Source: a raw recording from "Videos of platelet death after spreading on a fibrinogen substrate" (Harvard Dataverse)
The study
The depositors filmed blood platelets on a 100 ug/ml fibrinogen substrate by epifluorescence, to follow platelets after they spread. There are three distinct source videos and no designated control. The file names of two suggest flow; for this one, whether flow was applied is not recorded. Species, label and any agonist are not recorded.

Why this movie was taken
It is one recording of that collection, not chosen for a particular event. It is the first and longest field (source frames 1-215 of 302) of a video that moves between fields and was split at the stage jumps; fields from one file are not independent experiments. Single panel, one grey channel. Bright outlines suggest a membrane or surface label (inferred); brightness is not a known readout of calcium or viability. About 0.096 um per pixel, field 46 x 34 um. Frame interval, real times and time since adhesion are unknown. Focus and stage position vary, so whole-field blur, shifts or brightness changes are likely instrumental. The brightest areas can be saturated. The source was a lossy pseudocoloured AVI, shown with 4x4 pixel averaging and one fixed contrast, without registration or bleach correction.

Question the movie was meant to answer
What, if anything, happens over time to the shape, edges and fluorescence of individual platelets on fibrinogen, and do platelets in the same field behave alike?

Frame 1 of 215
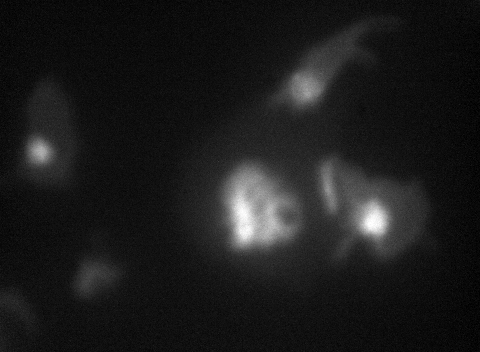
Platelets are small, anucleate cells built to stick and flatten. From other work, their integrin αIIbβ3 binds immobilised fibrinogen and signals through Src-family kinases and Syk, driving actin to push out filopodia and lamellipodia. Myosin meanwhile pulls granules and membranes toward a thicker centre. Once spread, a platelet may hold its shape, retract, migrate or, with sustained high calcium, turn procoagulant, rounding into a balloon and shedding vesicles. The recording asks which of these, if any, happens here, and whether neighbours agree.

Most of these platelets have already adhered and spread, but to different shapes. Two have a thin, dim sheet about 10 µm long or wide around a compact bright body, the "fried-egg" form; that body is probably the thick granule-rich centre, since widefield signal rises with thickness as well as label. A third is drawn into a long, forked tail, suggesting polarised adhesion or pulling, possibly by flow. The brightest cell is different, with a patchy, folded body and a dark round hollow at one side, perhaps a vacuole or a gap between membrane folds. A bright ridge at the edge of its spread neighbour may be a fold or ruffle. One still frame cannot show whether any edge is advancing or retracting.

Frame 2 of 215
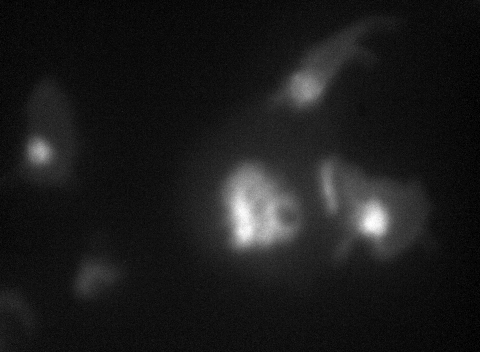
The platelets hold their shapes across this single interval: no spread edge advances or retracts, no cell rounds up or detaches, and the forked tail keeps both of its branches. The dark hollow in the brightest platelet and the ridge at its neighbour's edge also persist in the same places, so both are real structures of the cells rather than camera noise, though this does not settle whether the hollow is a vacuole or a gap between folds, or whether the ridge is a stable fold or a slow ruffle.

Because the frame interval is unknown, this stillness says only that nothing here changes faster than one frame. It fits platelets whose adhesions are holding against any contractile pull, but a slow retraction or spread would look the same over so short a step.

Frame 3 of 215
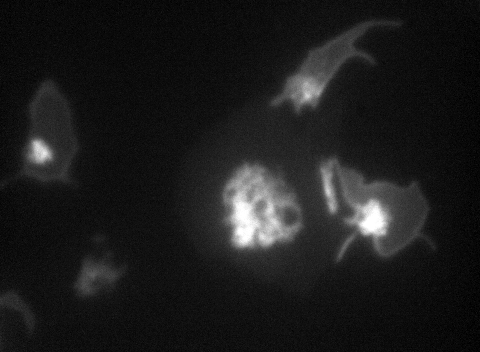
The platelets have probably not moved; sharper focus across the whole field now shows how they are anchored. The spread cells keep their outlines, but their sheets end in thin rims with pointed corners and concave stretches between them. That is the shape expected when cortical tension pulls against a few firm adhesions. Slender processes extend from the spread platelet on the right, and short spikes from the body of the fork-tailed one. They could be filopodia or retraction fibres left by an edge that withdrew earlier, and only later movement can tell.

The brightest platelet contains several rounded hollows, not just one, which favours vacuoles or a dilated open canalicular system, although a tight cluster of platelets or vesicles is possible. I would correct the ridge: a dark gap separates most of it from the neighbour's sheet, so it may be a strip joined at one end or a separate fragment, rather than a simple edge ruffle.

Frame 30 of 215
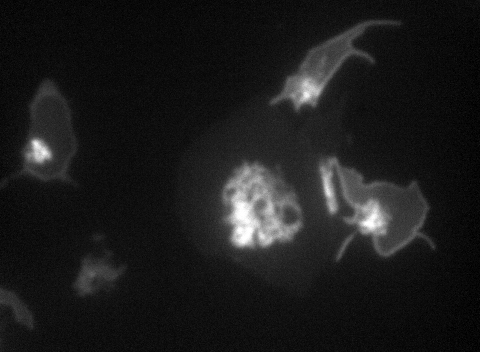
The spread platelets keep their outlines while some of their contents rearrange. In the right-hand platelet, the compact centre gradually loses brightness and becomes patchier, while its rim, corners and slender processes stay put. Its granules and membranes may be loosening or flattening, without the edge retracting. Bleaching or focus could contribute, although the brightest cell dims much less, as far as saturation lets us judge. The fixed process tips suggest anchored fibres rather than probing filopodia.

The partly visible cell in the lower-left corner behaves differently: its curved margin flattens into a slanted band, probably through local retraction or folding, with most of the cell out of view.

I would correct the brightest cell's form: its folded body sits within a very faint, angular sheet nearly 20 µm long, better explained by a thin lamella than by glare. It is therefore also spread, and unusually large; a giant platelet or another cell type is possible. Its hollows persist, so they are stable compartments or folds over this interval.

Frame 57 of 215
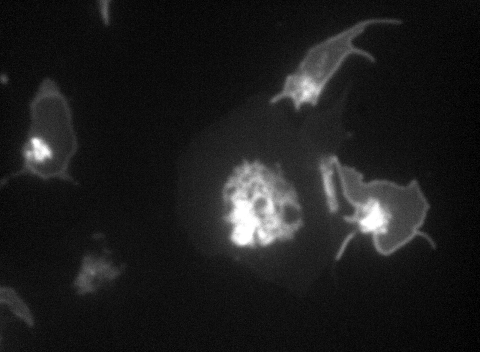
The right-hand platelet's centre gathers signal again while its boundary stays anchored. The patchy core brightens into a dense, compact mass, yet the rim, corners and process tips hold position. The neighbouring strip dims over the same period, so illumination or bleaching alone cannot explain both changes. Granules and membranes are probably being drawn together or stacked more thickly by actomyosin, although part of the rise is shared with the left-hand platelet's centre and comes with sharper focus at the end. The earlier dimming therefore looks reversible rather than the start of lasting dispersal. The strip's upper end still appears joined to the sheet, favouring a folded margin over a free fragment.

The left-hand platelet also changes inside a fixed outline: the brighter cap at its narrow end deepens by about 0.3 µm toward the core, perhaps membrane or lamella thickening or folding back from that edge.

A tapered process from a cell outside the field enters at the upper margin. It is absent at frame 53, nearly 2 µm long at frame 54, and about 0.7 µm longer by frame 57. So abrupt an arrival suggests a process swinging or settling into focus and then lengthening or sliding, rather than growth from nothing in view.

The giant cell's faint lamella is clearer but shows no advance, and its hollows persist.

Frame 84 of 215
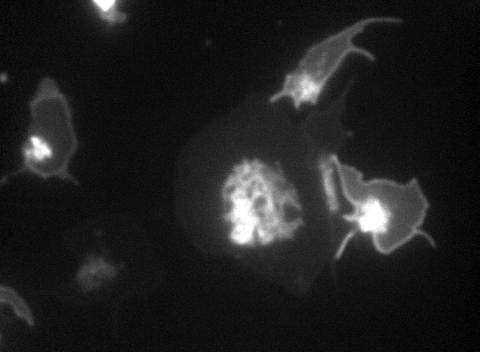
The cell at the upper margin brings its body into the field behind its process. The process first lengthens by almost 1 µm and broadens to about frame 64; then, as a very bright body arrives within a few frames, the point draws back by roughly 0.8 µm and becomes a blunt front with a side lobe. Its neighbours do not move, so this is the cell's own movement. Crawling, settling onto the fibrinogen or displacement by flow all remain possible, but the pulled-in point suggests that its first contact did not hold.

The lower-left cell's patchy centre starts to fade in the last two or three frames, and a faint, broad sheet with a trailing process becomes detectable around it. This is probably a thinly spread cell whose central contents are beginning to change.

The right-hand platelet keeps building its dense centre, about 17% brighter between equally sharp frames even though part is saturated, without its rim or process tips withdrawing. The giant cell's folded body dims slightly and the left-hand platelet's core ends little changed, so the cells are not changing together. Contents are probably still gathering or thickening in the first. The left-hand platelet's cap deepens by a further 0.3 µm.

I would correct the giant cell's pointed corner: a curved inner border suggests a separate, overlapping sheet.

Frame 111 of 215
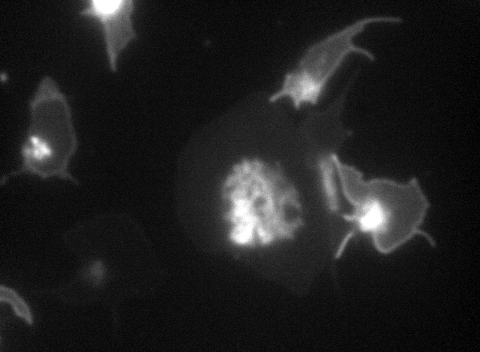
The cell at the upper margin is now spreading actively. A narrow point shoots out from its front early in the interval, about 3 µm within the first few frames, then creeps roughly 2 µm further while a thin, cornered sheet fills in beside it. A short spike also appears on its other side. This order suggests a filopodium-like process backed by actin-driven lamellar growth, the sequence seen on fibrinogen in other work, where the second step is often only partial (PMC7281675), although unfolding of existing membrane is possible. The bright body advances much less than the tip, so drift or displacement by flow no longer explains the change well.

The lower-left cell loses most of its patchy centre within about eight frames. The bright patch shrinks from roughly 10 to 4 µm², outlying pieces first, leaving a small round spot, while the sheet's outline holds and its signal does not rise. Simple flattening or spreading of the contents should have kept the total, but the cell's total falls by about a third. Loss is therefore likelier, by release of contents or label or by detachment or lifting of material lying on the cell; the movie cannot separate these. Its neighbours do not fade with it, so bleaching is a poor explanation.

The right-hand platelet stops enlarging its dense core, which looks slightly smaller, but slight defocus limits that reading. Its rim and process tips still hold, as do the fork-tailed and left-hand platelets' outlines, while the left-hand cap deepens by another 0.2 µm.

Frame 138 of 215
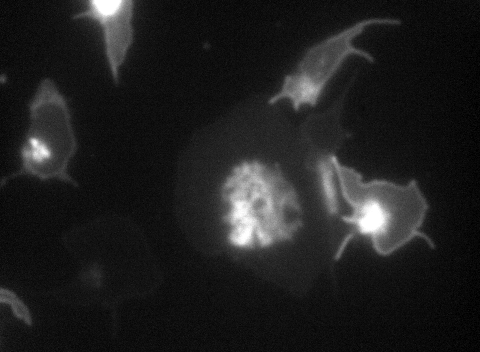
The cell at the upper margin keeps extending, but it is now elongating rather than widening. Its pointed tip gains about 1 µm and slows as it goes, from roughly 0.5 to 0.2 µm per nine frames, while the side corner beside it is drawn in and the sheet becomes a smoother, brighter wedge. The spike on its other side also lengthens slightly. Actin growth at the tip probably continues against rising membrane or cortical tension as that tension pulls the less firmly anchored flank straight, though sliding of the bright body toward the tip could contribute.

The right-hand platelet's core dims and then recovers, but the giant cell, the fork-tailed platelet and the left-hand platelet's core dip and recover over the same frames, so this is mostly a shared change in illumination or focus, not a pause and restart in gathering. The core and its surrounding sheet do end somewhat brighter relative to the giant cell, which leaves room for a modest further thickening; its rim and process tips hold. The lower-left spot fades further without its sheet changing outline. The left-hand platelet's cap deepens by about 0.2 µm, still inside a fixed edge.

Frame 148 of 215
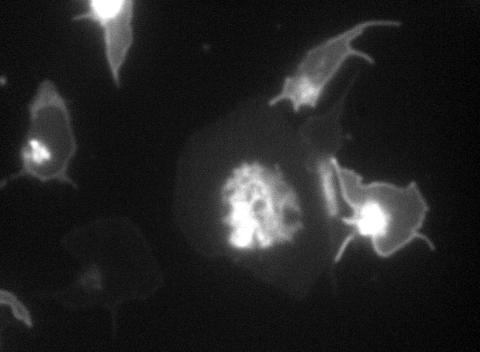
The upper-margin cell's extension has nearly stalled. Allowing for a slight shift shared by the field, its tip gains at most about 0.1–0.2 µm, while its tapered flank and side spike keep their form. Tip growth is probably now balanced by cortical tension or limited by available membrane, though over this shorter interval a pause cannot be told from a stop. The other platelets keep their corners, branches and process tips, so their adhesions still hold.

The giant cell's folds brighten without changing their arrangement or hollows, and the right-hand platelet's core and neighbouring strip brighten too. The thin sheets of separate cells rise together by around a tenth, with a smaller rise in the background, so a shared change in illumination, exposure or label is likelier than simultaneous gathering of contents. The clearer curved border above the strip, continuing into a long taper, again supports a separate, thinly spread sheet.

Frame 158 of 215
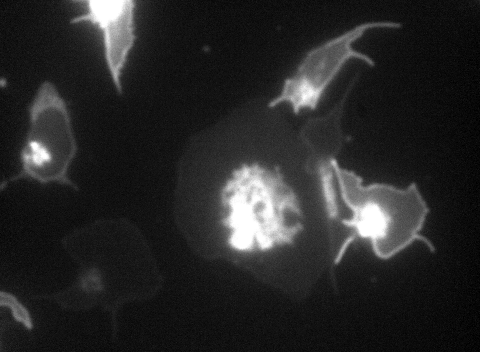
The upper-margin cell starts extending again, so its near-stall was a pause. Allowing for the small shift shared by the field, its pointed tip gains roughly 0.5-0.6 µm, gradually rather than in a burst. From about frame 155 the flank facing the giant cell changes from smooth to finely serrated and bulges slightly outward, while the opposite spike persists. The flank was smooth a few frames earlier at nearly the same focus, so the serrations are new. Small actin-driven protrusions are probably probing along that flank as the tip grows, though tension between adhesion points could also produce such an edge.

The other platelets hold their corners, branches and process tips, so clear edge movement in this interval remains confined to this one cell. The giant cell's folds brighten further and more of its lower lobe saturates, but its hollows and lamella outline stay put. The thin sheets of unconnected cells brighten with it, as does the background, so a shared change in light or label explains most of this better than thickening of the folds. The lower-left cell's small central spot now looks ring-like.

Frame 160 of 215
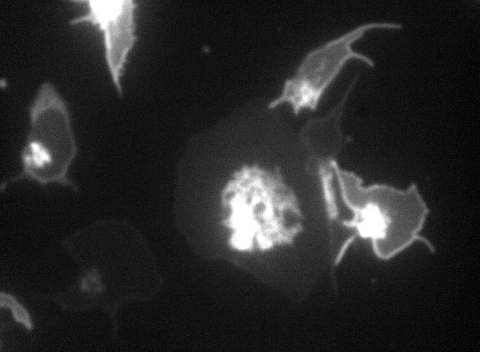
The platelets hold their shapes over these two frames, and what changes is mainly how clearly their structure is seen. The giant cell's folds separate into a finer mesh around the same hollows, the right-hand platelet's core shows a lobed outline instead of a smooth one, and the fork-tailed platelet's body resolves into small patches. Simultaneous sharpening across separate cells points to focus, not a shared contraction or secretion. The lobed core does suggest that its contents are packed as several clumps or folds, with earlier blur and saturation hiding them.

The upper-margin cell's serrated flank persists and now resolves into short separate spikes, favouring small filopodia or adhesion-held points over a smooth edge under tension. Its tip gains at most about 0.2 µm beyond the slight field shift, too little to separate from sharper focus, so continued extension is possible but not shown. Elsewhere corners, branches and process tips stay anchored.

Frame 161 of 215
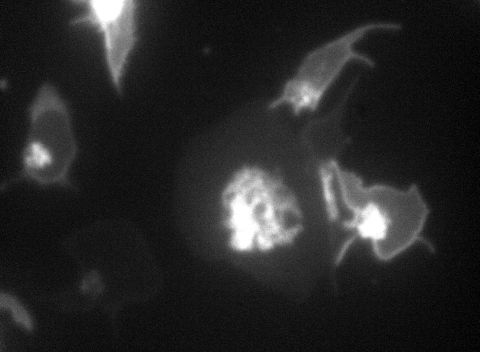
The platelets do not visibly change over this single frame: their corners, forked tail and process tips stay put, and the giant cell keeps its folds and hollows. Its faint lamella, the thin overlapping sheet and the lower-left cell's sheet all become harder to see at once, but that is a loss of focus across the field. Separate cells would not be expected to withdraw their sheets together while their anchored processes held still.

The blur makes the upper-margin cell's tip fainter, without clear retraction, and softens its flank. The flank nevertheless stays uneven, more so than in the smooth, sharper views before frame 155, so blur alone does not turn one form into the other. The short spikes are therefore real and recent, probably small filopodia or adhesion-held points.

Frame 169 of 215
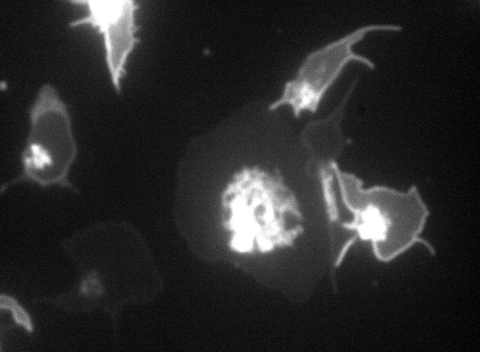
The upper-margin cell's flank keeps growing while its tip gives way slightly. The flank's short nubs lengthen into separate spikes, the longest about 0.6 µm, and they grow even before focus has fully returned, so this is protrusion rather than better resolution. They are probably small filopodia, now also present close to the tip. The tip itself holds until about frame 167, then slips back by roughly 0.3 µm within two frames at steady focus. Its foremost adhesion has probably yielded to cortical tension.

The other platelets hold their positions as focus returns. The giant cell's lamella reappears with a crisp outline of straight and shallowly scalloped stretches between blunt corners, and the lower-left sheet regains its angular border and trailing processes. Both sheets had therefore stayed spread through the blur, probably held by peripheral adhesions under cortical tension.

The thin sheet above the bright strip now narrows onto the strip's upper end, and a faint tail continues beyond the lower end. I would therefore revise the folded-margin reading: the strip could be the thick body of a separate, elongated platelet touching the right-hand one, although overlap still prevents certainty.

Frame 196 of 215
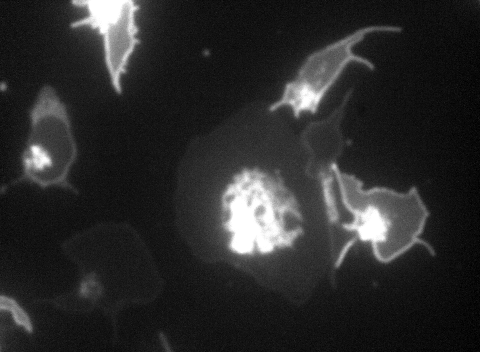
A thin process enters at the lower margin late in the interval and lengthens to about 2 µm in view while its neighbours stay put. This is probably a filopodium-like extension from a cell outside the field, echoing how the upper-margin cell first appeared, but a moving cell carrying an existing process would look the same.

The thin sheet above the strip, meanwhile, pulls in its long taper. The tip withdraws gradually by roughly 1 µm, and the remaining stalk looks thicker and clearer, so defocus is an unlikely cause. Its outermost adhesion has probably given way to cortical tension. The faint tail below the strip also shortens by about 0.6 µm. Drawing in at both ends over the same frames suits one elongated platelet with the strip as its body.

The left-hand platelet's cap deepens by almost 0.3 µm behind a fixed edge. The upper-margin cell keeps its flank spikes and shows no lasting tip advance, and the giant, fork-tailed and right-hand platelets keep their outlines. Edge retraction is therefore local, not shared by the field.

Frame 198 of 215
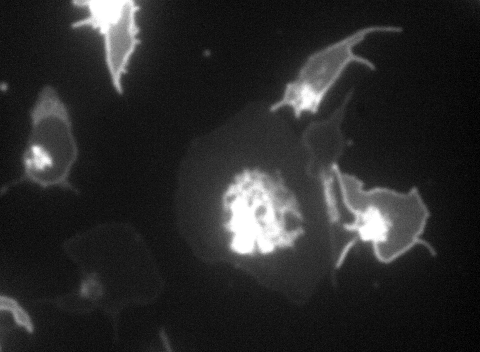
The platelets stay anchored over these two frames, with one small exception at the lower margin. The process that recently entered there appears to reach a few tenths of a micrometre further in, against the slight shift shared by the field. That would continue its earlier lengthening and suits a filopodium-like extension, but with its cell out of view, movement of the whole cell remains possible.

The giant cell's hollows and the cleft between its lower lobes seem to fill in briefly, then return in the same arrangement, while every rim and thin sheet softens and recovers with them. This is a passing loss of focus, not folding or secretion, and the unchanged pattern supports stable internal compartments or folds.

The thin sheet above the strip keeps its shortened taper once sharp again, so its retraction was real but has not visibly continued. The upper-margin cell's tip and flank spikes also hold.

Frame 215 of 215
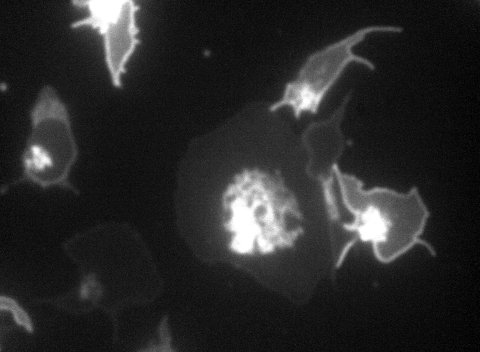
The upper-margin cell now gives up some of the ground it gained. Its sharp tip pulls back by about 0.6 µm, mostly around frames 200-202, then holds as a blunter end while the flank spikes stay put. The tip's adhesions have probably slipped or let go under cortical tension, leaving those farther back to hold the cell.

The cell at the lower margin does the opposite. Its thin process thickens early, reaches about 1.2 µm further in, and by the end a dim, widening sheet enters beside it. This suits a lamella spreading behind a filopodium-like tip, though slow movement of the whole cell into view could look similar.

The bright strip shortens by about 0.8 µm, mainly as its upper end draws down from the thin sheet and leaves a dimmer neck, while the faint tail below it also shortens slightly. This fits a continuing pull toward the middle of one elongated platelet. The left-hand platelet's cap deepens again by about 0.2 µm, but its outline stays fixed, as do those of the giant, fork-tailed and right-hand platelets. Over the recording, then, neighbours differ: most stay anchored while a few margins extend or withdraw, and none visibly rounds up into a procoagulant balloon.

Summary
Platelets spread when integrin αIIbβ3 binds fibrinogen and drives actin outward, while myosin gathers contents centrally (known from other work). Most cells here were already spread at frame 1, and the fork-tailed, right-hand and giant cells held their corners and processes to frame 215, probably by firm peripheral adhesions. Interiors were less fixed. The right-hand platelet's core dimmed by frame 30, then became denser by frames 57-84 behind a steady rim. The lower-left cell lost about two-fifths of its total signal in frames 82-92, its patchy centre shrinking to a spot while its broad sheet held. The left-hand platelet's bright cap deepened steadily, from about 1.3 to 3.1 µm, inside a fixed edge.

A few margins moved. The upper-margin cell's process appeared abruptly at frame 54 and drew back as the body entered by frame 72; the cell then shot out a point near frames 84-88 and filled in a sheet. It lengthened intermittently to about frame 160, grew flank spikes from about frame 155, and withdrew its tip by roughly 0.3 µm near frame 168 and 0.6 µm after frame 198. An elongated platelet, probably the thin sheet, bright strip and faint tail together, drew in at both ends from frame 169. A process entering below lengthened and a sheet followed it. Shared brightening after about frame 138 and focus drift limit brightness readings.

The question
The movie answers partly. The platelets do not behave alike: most keep their outlines (frames 57, 148 and 215), while a few margins extend or retract locally. The upper-margin cell does both (frames 54-160, then 167-169 and 198-215), and the thin sheet's taper retracts by about 1 µm (169-196). Fluorescence also differs: the right-hand core brightens while its neighbouring strip dims (30-57), and the lower-left centre fades alone (82-92). Many later brightness changes are shared by all cells and the background, so they say nothing about any one platelet. No cell visibly rounds up, balloons or detaches. Rates, initial spreading and causes remain unanswered without real times, known label, flow or agonist, and this is one field without a control.

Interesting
1. The lower-left cell's centre vanishes over about ten frames without its sheet brightening, so its contents do not simply spread out. Confidence in the loss is high and in its cause low: release, loss of label, or detachment or lifting of overlying material would look alike. A granule marker with a separate membrane label and confocal volumes would separate them.

2. The left-hand platelet's cap deepens by about 1.8 µm in all, its inner border moving toward the core behind a nearly fixed outline. Confidence in the movement is high, in its meaning low: membrane may be folding back, thickening or lifting. Interference reflection with actin imaging could distinguish folding, detachment and actin flow.

3. The right-hand platelet's core condenses while its edge holds, suggesting that central contraction is partly uncoupled from peripheral adhesion. Confidence is moderate, because height, focus and saturation affect brightness. Granule and membrane markers in confocal volumes, with and without blebbistatin, would test it. The giant cell's stable hollows, possibly vacuoles or a dilated open canalicular system, also remain unidentified.

